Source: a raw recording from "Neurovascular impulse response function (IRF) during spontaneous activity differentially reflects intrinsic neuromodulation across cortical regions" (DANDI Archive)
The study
The authors image the dorsal cortex of awake, head-fixed mice during spontaneous activity, to ask whether coupling between neuronal activity and blood vessels depends on neuromodulation and arousal, and differs across regions.

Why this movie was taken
It is one of many such runs, not chosen for its content and possibly uneventful. Male Thy1-jRGECO1a mouse with a GRAB-NE sensor; no stimulus. Wide-field view of one hemisphere, front up, midline left; single cells are not resolved. Four simultaneous panels, brighter meaning more, left to right: neuronal calcium (jRGECO1a, -5.5 to +5.4% dF/F); norepinephrine (GRAB-NE, -2.9 to +1.9% dF/F); total hemoglobin (blood volume, -3.7 to +3.8 uM); deoxyhemoglobin (-3.4 to +7.6 uM). These are processed change-from-baseline movies, lightly smoothed, two 10 Hz frames averaged (0.2 s per frame), 0 to 37.4 s. Vessel outlines or dimming in panels 1-2 can be artefacts. Black is outside the brain mask. No scale is recorded. Recorded separately: pupil (run median 0.22 of eye diameter) was about 0.26-0.27 at 9-15 s and 0.26-0.30 from 27 s, otherwise 0.17-0.22; whisking was raised around 7.5-10.5, 12-16.5 and 25.5-36 s.

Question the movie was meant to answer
How do calcium, norepinephrine, blood volume and deoxyhemoglobin vary over time and across the cortex, and how do they relate to each other and to arousal?

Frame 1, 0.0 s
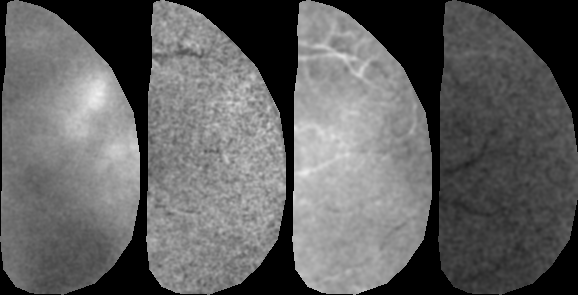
This is the dorsal cortex of an awake mouse, where excitatory neurons, noradrenergic axons from the locus coeruleus and blood vessels interact. jRGECO1a reports calcium in Thy1-expressing, mostly pyramidal neurons, pooled over many cells and their processes. GRAB-NE reports extracellular norepinephrine. In other work, local activity dilates arterioles within about a second or two; inflow then raises total hemoglobin and washes out deoxyhemoglobin, because oxygen delivery exceeds consumption. Norepinephrine, released with arousal, can excite neurons but also constrict vessels, so the coupling may shift with state. This run tests that without a stimulus.

At the start, the mouse is in a low-arousal period by its small pupil. Neurons are active locally: calcium is raised in an anterolateral patch and a weaker one behind it, probably in lateral sensorimotor or somatosensory cortex, while posterior cortex is low. Norepinephrine is near baseline and diffuse, with only a slight lateral bias. Blood volume is modestly raised, most clearly in frontal and midline-reaching surface vessels rather than over the calcium patch. Deoxyhemoglobin is near or slightly below baseline, and lowest along medial vessels, one of which matches a vessel with raised volume. That suggests well-oxygenated inflow, probably left over from activity before the recording.

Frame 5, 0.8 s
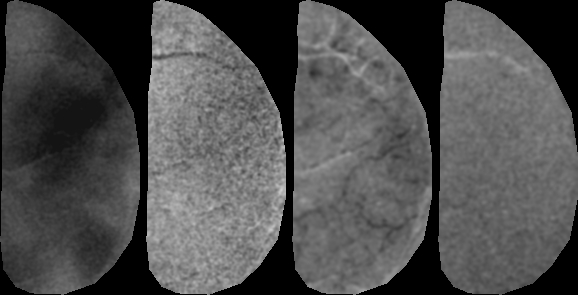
Cortical neurons swing from local activity into a widespread quiet phase. The anterolateral calcium patch is gone by 0.4 s, and by 0.8 s calcium is far below baseline from lateral sensorimotor cortex toward the midline, with a smaller trough posterolaterally. At this small pupil size, that is probably a synchronized pause in firing, as in the slow fluctuations of quiet wakefulness.

Blood volume falls too, most sharply along branching lateral vessels that are probably constricting arterioles. Deoxyhemoglobin rises to slightly above baseline almost everywhere, suggesting that oxygen-rich inflow is waning. Because this begins by 0.4 s, before the deepest calcium trough, it more likely follows an earlier decline in activity. In frontal cortex two vessels run side by side: a branched one that stands out in blood volume, probably an artery, and a smooth one that stands out in deoxyhemoglobin, a vein. The central medial vessel noted earlier was raised in volume and low in deoxyhemoglobin, so it may have been a vein draining oxygen-rich blood rather than an artery supplying it.

Norepinephrine fluctuates, ending higher medially and posteriorly than laterally, with no clear arousal surge.

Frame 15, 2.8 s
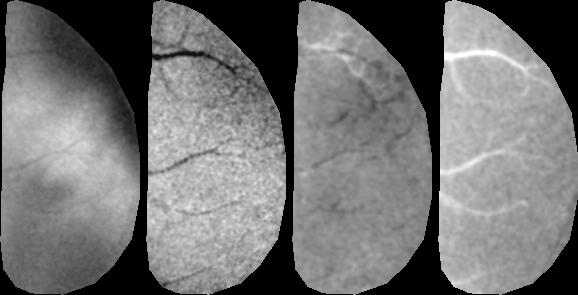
Blood flow reaches a low point and begins to recover, while neurons move from brief local bursts to broad activation. Right after the quiet phase, lateral neurons fire strongly at 1.0 s, probably in somatosensory cortex, and are quiet again by 1.4 s. Total hemoglobin is lowest at about 1.4-1.8 s, along lateral branching vessels with no deoxyhemoglobin counterpart; this supports constricting arterioles. That is about 1 s after the calcium trough, a plausible neurovascular delay, although the decline began earlier. Lateral tissue regains volume ahead of central cortex by 2.0 s, about 1 s after its own burst, which fits local coupling.

Deoxyhemoglobin climbs until about 2.2 s and then levels off, most strongly in vessels running to the midline. These are veins, now carrying less oxygenated blood; the central one has even lost volume.

Neurons in anterolateral cortex stay deeply quiet at 1.8-2.4 s while a small medial patch stays active. At 2.6-2.8 s calcium rises across central cortex, sparing the anterolateral edge. Volume was already recovering, so this surge did not start that recovery.

Norepinephrine peaks diffusely near 1.2 s, then dips anterolaterally along with calcium; its dark vessels are probably hemoglobin absorption.

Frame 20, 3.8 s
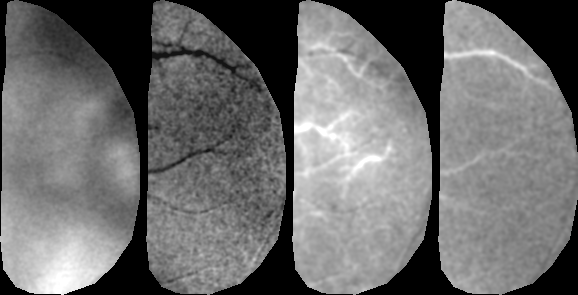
Blood vessels in central cortex now dilate, and oxygen-rich blood begins to flush the tissue. Branching vessels brighten in total hemoglobin from about 3.4 s and strongly by 3.8 s. They have no deoxyhemoglobin counterpart, so they are probably pial arterioles, and at least one branch was among those low in volume at 2.8 s. Meanwhile deoxyhemoglobin falls across the tissue and fades from the central and posterior veins.

The dilation follows repeated calcium activity in central cortex by roughly 0.6-1 s, consistent with neurovascular coupling. Anterolateral cortex, where neurons stayed quieter, lags in volume. Activity then shifts: the central wedge fades after 3.4 s, and posterior neurons, probably visual cortex, activate strongly by 3.8 s, too recently for a clear local vascular response.

GRAB-NE falls from about 3.0 s, most in frontal and central cortex. Norepinephrine may be declining, perhaps permitting dilation, but rising hemoglobin absorption could contribute.

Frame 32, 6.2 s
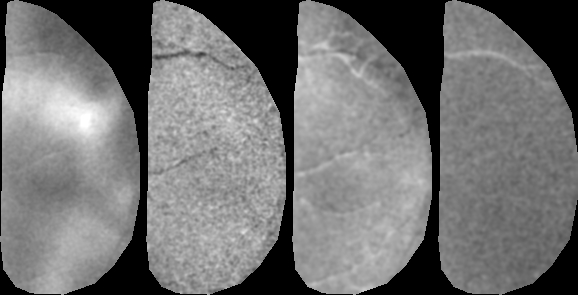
The central arterioles hold their dilation until about 5.0 s, then relax toward baseline tone: their bright branches fade by 5.4 s and are gone by 5.8 s. Central neurons had mostly quieted from 4.4 s, so the decline again trails activity by roughly a second. The washout is only partial. Tissue deoxyhemoglobin falls from about 4 uM above baseline at 2.2 s to a low of about 0.7 uM above it at 5.2-5.4 s, just after the dilation, and then creeps back up. Inflow has therefore repaid most of the oxygen debt without creating a surplus. The central vein loses its deoxyhemoglobin signal against the tissue; the frontal vein clears only partly.

Neuronal activity moves between regions within about 0.4 s. The posterior burst ends by 4.2 s; lateral cortex, probably somatosensory, activates at 4.4-5.0 s and strongly at 5.8 s. At 6.0 s neurons from frontomedial to lateral cortex fire together in the broadest and strongest burst yet, which shrinks to an anterolateral-to-medial band at 6.2 s. The posterior burst is followed by only faint posterior vessel filling, so a brief burst may recruit little flow. The later bursts are too recent to judge.

GRAB-NE fluctuates diffusely, and its rise at 6.2 s is too brief to call arousal.

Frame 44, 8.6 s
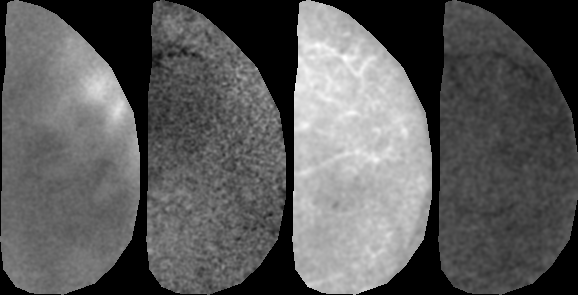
The burst at 6.0-6.2 s is followed by a local vascular response, which then becomes cortex-wide. Frontal-medial arterioles and a vessel at the lateral edge fill at 7.0-7.4 s, about 1 s after neurons in both territories fired, while a central patch that was quiet at 7.0-7.4 s keeps low blood volume at 7.8-8.2 s. Both fit regional neurovascular coupling.

As whisking starts, neurons fire along the anterolateral edge (7.4 s), then across central cortex (7.6-7.8 s), and quiet again by 8.6 s except for two anterolateral foci. Volume climbs nearly everywhere at 8.2-8.4 s, with arterioles standing out. Tissue deoxyhemoglobin drops below baseline by 8.6 s and the frontal vein falls below its surroundings, so its outflow is now oxygen-rich. The delay of about 0.6-0.8 s fits the central burst, but the near-uniform change includes less active posterior cortex, so a brain-wide or systemic, movement-linked drive probably contributes.

GRAB-NE dips at 6.6-7.0 s, recovers, then falls frontomedially at 8.6 s. Whisking thus begins without a clear norepinephrine rise, although hemoglobin absorption could mask one.

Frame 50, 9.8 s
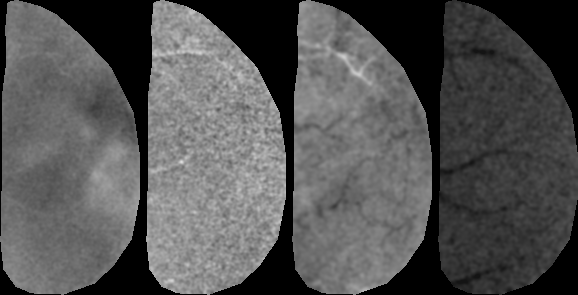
The cortex-wide dilation now reverses, and central and posterior arterioles constrict as norepinephrine climbs back toward baseline. Blood volume falls from about 9.0 s. By 9.6-9.8 s, branches without a deoxyhemoglobin counterpart drop below the surrounding tissue, including a medial one that was filled at 8.6 s. The frontal arteriole loses volume as well, but it remains above baseline and above its surroundings. Neurons in nearby anterolateral cortex fired until 9.0 s, so local activity may be slowing its constriction.

Veins carry the oxygen surplus slightly later than the arterioles dilate: tissue and venous deoxyhemoglobin are lowest near 9.0 s, about half a second after the volume peak, then partly recover.

GRAB-NE rises from its low at 8.6 s to about baseline at 9.2 s and is still there at 9.8 s, as the pupil enlarges and after whisking began. Norepinephrine is therefore not yet clearly raised while volume drops, so fading central activity, which had peaked at 7.8 s, is at least as good an explanation for the start of the constriction. Falling hemoglobin absorption could also inflate this partial rise; the bright veins are such an artefact.

Neuronal activity moves to lateral, probably somatosensory, cortex from 9.4 s while the anterolateral focus falls silent.

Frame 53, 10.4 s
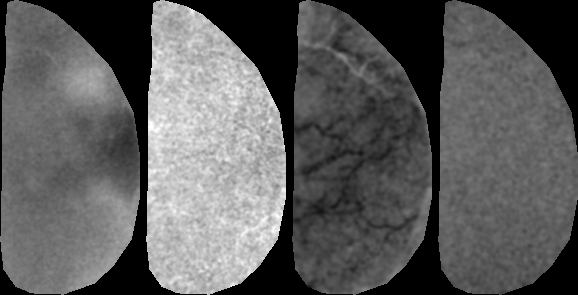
Norepinephrine release spreads as the pupil stays enlarged, and the cortical circulation passes from relaxation to active-looking constriction. GRAB-NE moves above baseline at 10.0 s and is high almost everywhere by 10.4 s. Deoxyhemoglobin is rising over the same interval, which should dim the sensor, so a real norepinephrine rise is more likely than reduced hemoglobin absorption, although the bright posterolateral vessel in GRAB-NE is such an artefact. Blood volume was already falling from 8.8 s and crossed its baseline by 9.8 s; it keeps dropping along central and posterior arterioles. Because constriction began earlier, norepinephrine probably deepens it rather than starting it.

Lateral neurons weakly active at 9.4-9.8 s fall into a deep trough by 10.2 s, and their tissue loses volume instead of filling; constriction may be overriding local dilation. Neurons in anterolateral cortex fire from 10.0 s. The nearby frontal arteriole still stands out from its surroundings, but it has itself dropped below baseline, so it takes part in the constriction.

Deoxyhemoglobin rises to slightly above baseline despite falling volume, so oxygenation is declining. The central and posterior veins lose their low-deoxyhemoglobin signal and also lose volume, as expected when inflow wanes.

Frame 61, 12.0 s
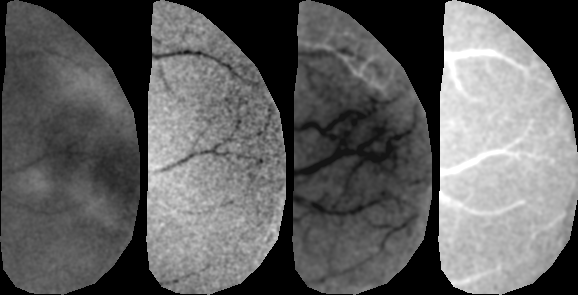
The cortex passes through a low-flow phase: vessels constrict to a minimum at about 11.0-11.4 s, and the blood left behind gives up more oxygen. Deoxyhemoglobin rises throughout the tissue and becomes very high in the frontal, central and posterior veins by 12.0 s. Much of central cortex is quiet, deepest at 11.2-11.4 s, so reduced delivery explains this better than increased consumption. That trough follows the volume fall and cannot have started it.

The upper central branch without a deoxyhemoglobin counterpart is probably a constricted arteriole; the thick branch below it is the central vein, whose apparent volume loss may be exaggerated by its large oxygenation change. Volume partly recovers by 12.0 s, before washout begins.

Anterolateral neurons fire at 10.8-11.0 and 11.4 s. The frontal arteriole still looks brighter than its surroundings, but it too is constricted: since 8.4 s it has lost about 4.2 uM, as much as the cortex on average, though less than the central and lateral arterioles (about 5.3-5.9 uM). Local activity may limit its constriction without preventing it. A recurring medial patch brings no filling.

GRAB-NE peaks near 10.6 s, then declines, most anterolaterally, while the pupil remains enlarged. Vessel outlines are hemoglobin absorption, and the large deoxyhemoglobin rise could account for much of this decline, so norepinephrine may still be high.

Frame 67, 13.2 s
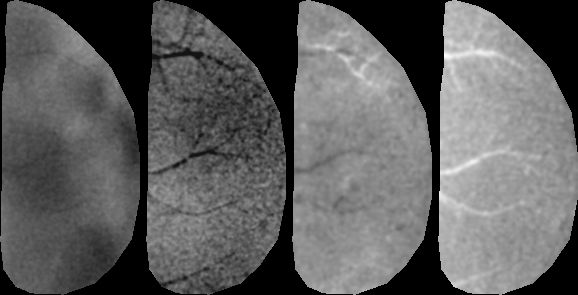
The constricted circulation relaxes, and fresh inflow then starts to reverse the oxygen debt. Blood volume climbs to about baseline by 12.8-13.0 s, with the upper central arterioles losing their deficit first. Tissue and venous deoxyhemoglobin are highest at 12.4-12.6 s, about 5.5 uM above baseline in tissue, and only then fall; they are still above baseline at 13.2 s. Volume had started to recover by 11.6 s, so washout lags it by about 1 s, which fits oxygenated blood having to pass through the capillaries. The central vein is slowest to recover, as expected from its late position in the flow.

Central neurons stay mostly quiet through 12.6 s despite brief anterolateral and lateral bursts at 12.2-12.4 s, and calcium rises more broadly only at 13.2 s. Local activity therefore probably did not drive this near-uniform refilling. GRAB-NE has drifted down since 10.6 s and drops further at 13.0-13.2 s, so norepinephrine withdrawal is a candidate. However, most of the earlier decline came while deoxyhemoglobin, which dims the sensor, was climbing, and the clearest drop comes after volume has already recovered. Renewed whisking could add a systemic push, and passive relaxation after the constriction is also possible. The pupil remains enlarged.

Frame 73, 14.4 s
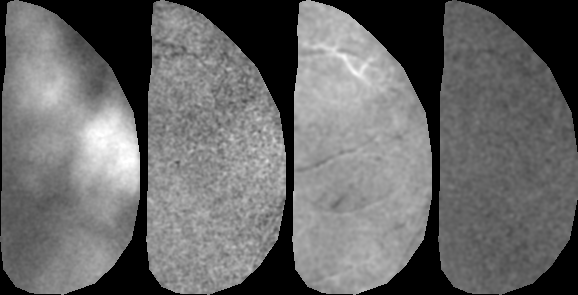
Fresh inflow now repays the oxygen debt. Blood volume rises above baseline across the cortex at 13.6 s, and deoxyhemoglobin drops steeply to near baseline by 13.8-14.0 s. The veins lose their excess at almost the same time as the tissue, so oxygen-rich blood has reached the outflow. Volume then slips slightly, but the frontal arteriole stays dilated and its territory is fullest at 13.8-14.0 s.

Neurons along the anterolateral edge fire for about 0.2 s at 13.4 s. Volume rises too soon and too broadly for that burst to start it, although it may help sustain the frontal filling; a whisking-linked systemic drive remains plausible. Lateral, probably somatosensory, neurons activate at 14.0 s and strongly at 14.4 s with a frontomedial patch, too recently to judge the vascular response.

GRAB-NE rebounds from its low at 13.2-13.4 s toward baseline by 13.8 s as the vein-shaped shadows fade with deoxyhemoglobin, so part of that low was probably hemoglobin absorption.

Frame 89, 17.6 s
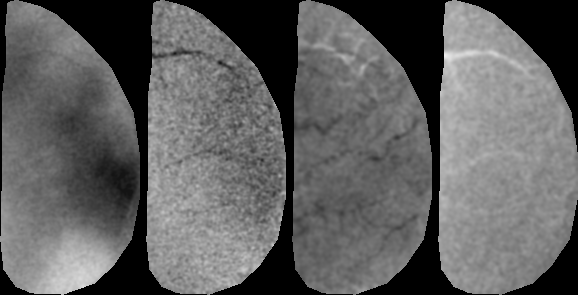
The cortex goes through another cycle of dilation, washout and constriction, and the dilation follows local activity. It starts from a brief setback: at 14.6-15.0 s blood volume drops abruptly by about 1 uM and lateral and central arterioles darken while lateral and central neurons are firing, so a whisking-linked systemic change is more likely than lost local drive. Volume then returns. Lateral neurons had fired at 14.4 s, and an arteriole toward that territory fills by 15.4 s. Activity moves to mediocentral cortex at 14.8-15.2 s, and central vessels fill by 15.6-16.0 s. Both delays are about 1 s, as expected for neurovascular coupling. Oxygen-rich blood then washes through: deoxyhemoglobin falls below baseline by 16.0 s and stays low in the central vein to 16.6 s.

As whisking ends, volume drops, starting in lateral arterioles at 16.6 s and spreading by 17.6 s. Deoxyhemoglobin rises and the frontal vein fills with deoxygenated blood. Central calcium had already fallen from its 15.2 s peak, so lost local drive may contribute; the deep lateral trough from 17.4 s comes too late to start it. Posterior neurons fire from 16.6 s without clear local filling.

GRAB-NE rises by about 1% from 16.0 to 16.4 s, just before volume falls, peaks at 17.0 s, then falls laterally. Norepinephrine could therefore contribute, but the rise is small, the pupil is small, and vein outlines show hemoglobin absorption.

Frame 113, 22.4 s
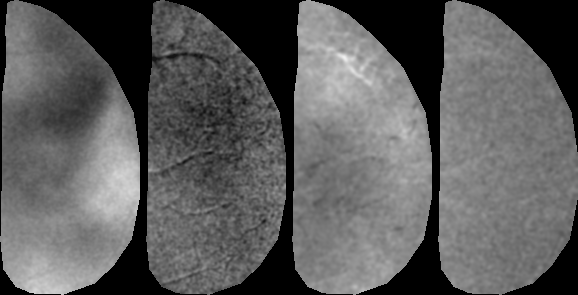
The cortex splits into a dilating front and a low-flow back, then evens out. Frontal and anterolateral neurons are active by 18.4 s, and the frontal arteriole and surrounding tissue fill most by 19.2 s, a delay of about 0.8 s that fits local coupling. The frontal vein clears its deoxyhemoglobin by 19.2 s, so oxygen-rich blood has reached its outflow. Meanwhile central and lateral neurons stay quiet, blood volume there stays low, and the central and posterior veins carry deoxygenated blood until about 20.0 s. Posterior neurons' earlier activity again brings no clear filling.

Neurons then activate in an arc from frontomedial to lateral cortex at 20.0 s. By 20.8 s, volume outside the front has recovered and tissue deoxyhemoglobin has dropped. Lateral neurons fire strongly at 22.4 s, too recently to judge.

GRAB-NE is low frontally while volume is high there, partly hemoglobin absorption. Its broad rise at 20.8 s and central fall by 22.4 s lack matching volume changes, so norepinephrine probably fluctuates without pupil dilation or a clear vascular effect.

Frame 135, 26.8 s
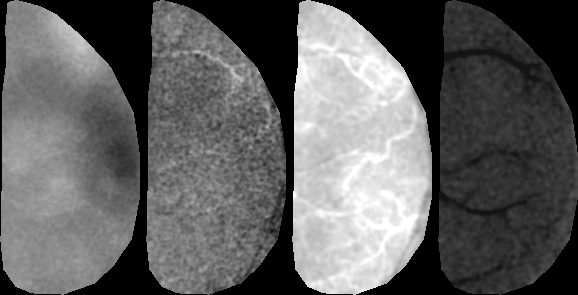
Neurons across much of the cortex fire together in the strongest burst so far, and the vessels answer with a large dilation and oxygen washout in two stages. First, lateral, medial and posterior neurons fire together at 22.6 s, and about 0.8 s later, by 23.4 s, lateral and posterolateral arterioles fill and volume rises across the whole cortex. Anterolateral neurons meanwhile stay in a deep trough for most of 23.2-25.0 s while lateral neurons fire strongly at 24.6 s. By 25.4 s lateral arterioles are filling again, but anterolateral tissue volume is low, so flow mirrors that local contrast.

At 25.2-25.4 s, around whisking onset, anterolateral, lateral and posterior neurons are all active; calcium has dropped sharply by 26.0 s. Lateral and posterior arterioles brighten by 26.0 s and the anterolateral network by 26.8 s, when tissue and venous deoxyhemoglobin are far below baseline: supply far exceeds consumption. Posterior filling shows that this region can dilate, although systemic drive may contribute.

GRAB-NE is at its lowest of the movie so far, about 2% below baseline from 23.6 to 26.6 s apart from brief returns. The largest dilation thus coincides with the weakest norepinephrine signal, consistent with withdrawn constrictor tone, although absorption by the extra blood adds to the dimming. Its partial recovery by 26.8 s, as the pupil is about to enlarge, is ambiguous: the bright frontal vein is a hemoglobin artefact.

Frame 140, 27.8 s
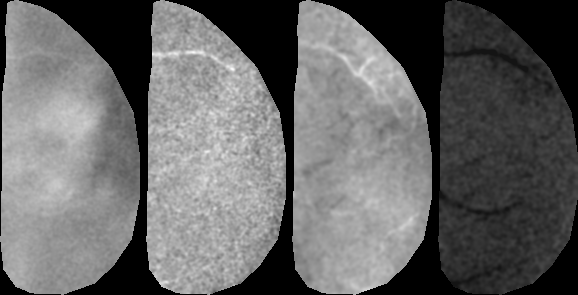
The large dilation collapses within about half a second, and the wave of oxygenated blood drains through the veins. Lateral and central arterioles fade first, at 27.0-27.2 s, and volume across the cortex drops most steeply at 27.2-27.6 s. At 27.2 s the central and posterior veins stand out in volume and are lowest in deoxyhemoglobin, then fade by 27.6-27.8 s, as expected for blood passing from arteries to outflow. Tissue deoxyhemoglobin only begins to recover, so the oxygen surplus outlasts the dilation.

The volume fall follows the sharp calcium drop at 26.0-26.2 s by roughly a second, consistent with lost local drive. Frontal anterolateral neurons instead fire until about 27.2 s, and the nearby frontal arteriole, though it loses about half its gain, is still raised while the central arterioles are back near baseline.

GRAB-NE climbs in two steps: from its minimum at 26.6 s to about 1% below baseline by 27.0 s, before the volume collapse, and to baseline at 27.8 s as the pupil enlarges and central neurons reactivate. Volume barely changes at either step, so hemoglobin absorption alone is unlikely. Rising norepinephrine may therefore help end the dilation together with lost local drive, although it has only returned to baseline here.

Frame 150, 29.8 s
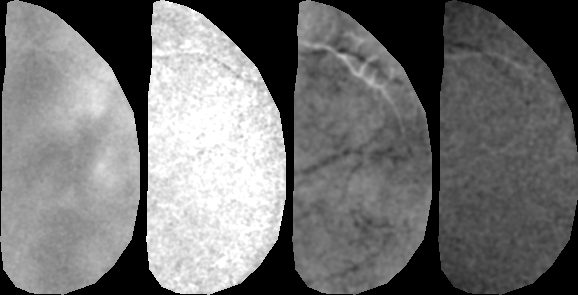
The largest norepinephrine rise of the movie so far now coincides with renewed constriction while the pupil is enlarged and whisking continues. GRAB-NE climbs steadily from 28.2 s and by 29.0 s reaches a plateau more than 1% above baseline, fluctuating there to 29.8 s and exceeding the display range over much of central cortex at 29.4 and 29.8 s. Blood volume and deoxyhemoglobin change too little over the climb to explain it by absorption, so norepinephrine release is probably real; the dark frontal vessel is absorption.

Volume slides from slightly above to below baseline over 28.0-29.8 s as central and posterior branches darken. Constriction thus accompanies the norepinephrine rise. Central neurons are active throughout 27.8-29.4 s, the most sustained activity of the movie so far, yet the vessels there do not fill, so lost local drive is a poor explanation, and norepinephrine or another systemic constrictor probably overrides coupling. The frontal arteriole keeps its contrast against its surroundings, but it has fallen with them from strong dilation to about baseline, so the constriction reaches it too.

As inflow wanes, tissue deoxyhemoglobin climbs to about baseline and the frontal vein reverses from oxygen-rich to relatively deoxygenated. Activity moves to lateral and anterolateral foci by 29.8 s, too recently to judge.

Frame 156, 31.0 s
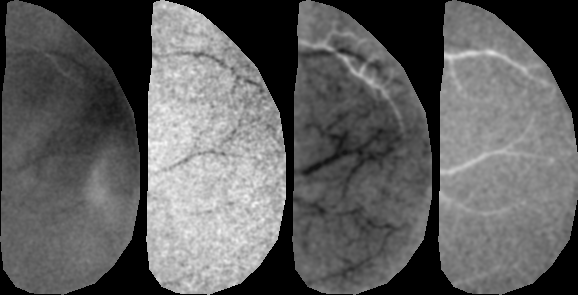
The cortex moves into deeper constriction, and its remaining blood becomes oxygen-poor. Central and posterior branches, several without a deoxyhemoglobin counterpart, darken progressively in blood volume. The frontal arteriole stops losing volume and holds close to baseline, so it now stands out more from its surroundings and its thin lateral extension is visible; neurons nearby were active at 29.8-30.4 s, so local drive may be opposing the constriction there. Deoxyhemoglobin rises throughout the tissue and becomes prominent in the frontal, central and posterior veins. Rising concentration in a shrinking blood volume means that oxygen delivery is falling short of consumption.

Lateral, probably somatosensory, neurons stay active from 29.8 s to 30.8 s, but their territory does not visibly refill, so constriction probably still overrides local coupling. Anterolateral neurons fire until about 30.6 s, then fall into a deep trough by 31.0 s, too late to have caused the volume loss.

GRAB-NE stays on its plateau to 30.4 s and then declines but remains above baseline, while the pupil is still enlarged. Constriction is deeper than when that plateau was reached, consistent with a delayed vascular effect. Deoxyhemoglobin rises by about 2.5 uM over the same interval, and its vein shadows suggest that absorption could explain most of the decline.

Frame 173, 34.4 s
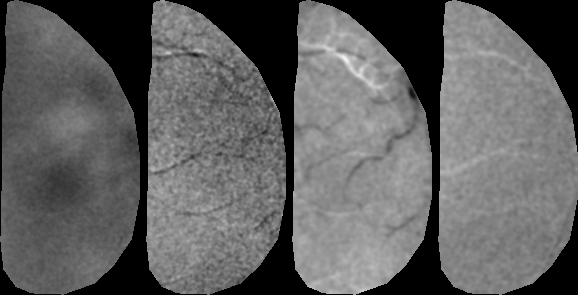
The constriction reaches its floor and releases, and fresh inflow then begins to clear the oxygen debt. Volume outside the frontal territory is lowest at 31.6-32.2 s and climbs in two steps, most of the way by 33.0 s and, after a brief relapse at 33.2-33.4 s, to slightly above baseline by 33.8-34.0 s. Tissue and venous deoxyhemoglobin peak at 32.4-32.6 s, under a second after the volume minimum, then fall by more than half, but they are still about 2 uM above baseline at 34.4 s, so washout is incomplete.

Lateral neurons fall into a very deep trough at 32.2 s and reactivate only by 32.8-33.4 s, while central neurons stay quiet, so local firing probably did not start this broad refilling. GRAB-NE fluctuates above baseline to 31.6 s, highest medially, and is back at baseline by 32.2 s, before most of the refilling. Norepinephrine withdrawal is a possible trigger, but rising deoxyhemoglobin dims the sensor over exactly this interval, so the drop may be largely absorption. Its further fall at 34.2-34.6 s, with deoxyhemoglobin falling, is more likely real but comes after the refilling.

The lateral extension of the frontal arteriole fades by 32.2 s, about 1 s after nearby neurons quieted. At 34.4 s a lateral arteriole trunk stays low in volume despite recent lateral firing, so tone recovers unevenly.

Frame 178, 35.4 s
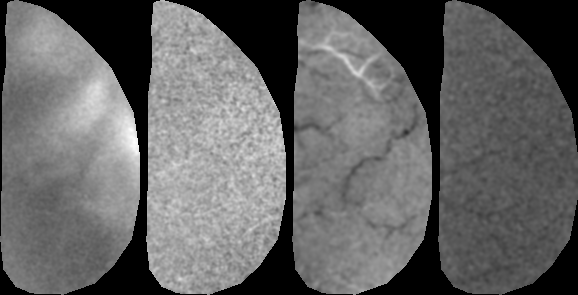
The cortex finishes repaying its oxygen debt while blood volume holds near baseline. Deoxyhemoglobin, still about 2 uM above baseline at 34.4 s, falls to about baseline by 35.2-35.4 s. The central and posterior veins lose their excess and end slightly below the tissue, showing that oxygen-rich inflow has reached the outflow.

Blood volume stays slightly raised until 35.2 s, then dips below baseline at 35.4 s as medial, lateral and posterior branches darken, while the frontal arteriole remains filled. One frame is too little to call this a lasting constriction. The lateral trunk had begun to regain volume, then lost it again. Central neurons were in a trough at 34.4-34.8 s, so lost local drive could contribute at the usual delay. GRAB-NE also climbs from 34.8 s to baseline, but its vein shadows fade with deoxyhemoglobin, so a norepinephrine rise is only partly supported.

Lateral, probably somatosensory, neurons activate at 34.8-35.2 s, and lateral-edge and anterolateral foci are strongly active at 35.4 s, too recently to judge their vascular effect.

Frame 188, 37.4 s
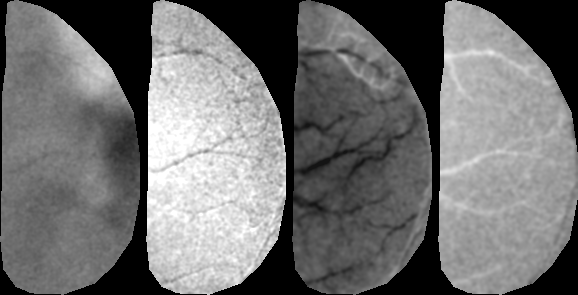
The cortical circulation moves into another strong constriction, and oxygen extraction from the reduced supply follows. Central, lateral and posterior branches darken from 36.0 s and blood volume is low by 36.4 s; tissue and venous deoxyhemoglobin rise from 36.2 s and are highest at 37.4 s, the delay expected when inflow wanes.

GRAB-NE steps up to about 1% above baseline at 35.6 s, while volume is still near baseline, and stays raised through most of the volume loss, so norepinephrine may promote it, as at 28.4 s. It sags at 37.0-37.2 s, as deoxyhemoglobin rises, and is high again medially at 37.4 s. Rising deoxyhemoglobin should dim the sensor, so that last rise is probably real, though it rests on one frame; dark veins are absorption.

Neurons do not explain the volume loss: anterolateral neurons fire strongly at 35.4-36.0 s, lateral neurons fire until 36.4 s without local filling, and the deep lateral trough at 37.4 s comes too late. The frontal arteriole joins the constriction, falling by almost as much as the cortex on average and dipping slightly below baseline. It only keeps its higher starting level, which makes it and its lateral loop stand out beside the dark frontal vein. The constriction is therefore close to cortex-wide, with the central and lateral arterioles losing the most.

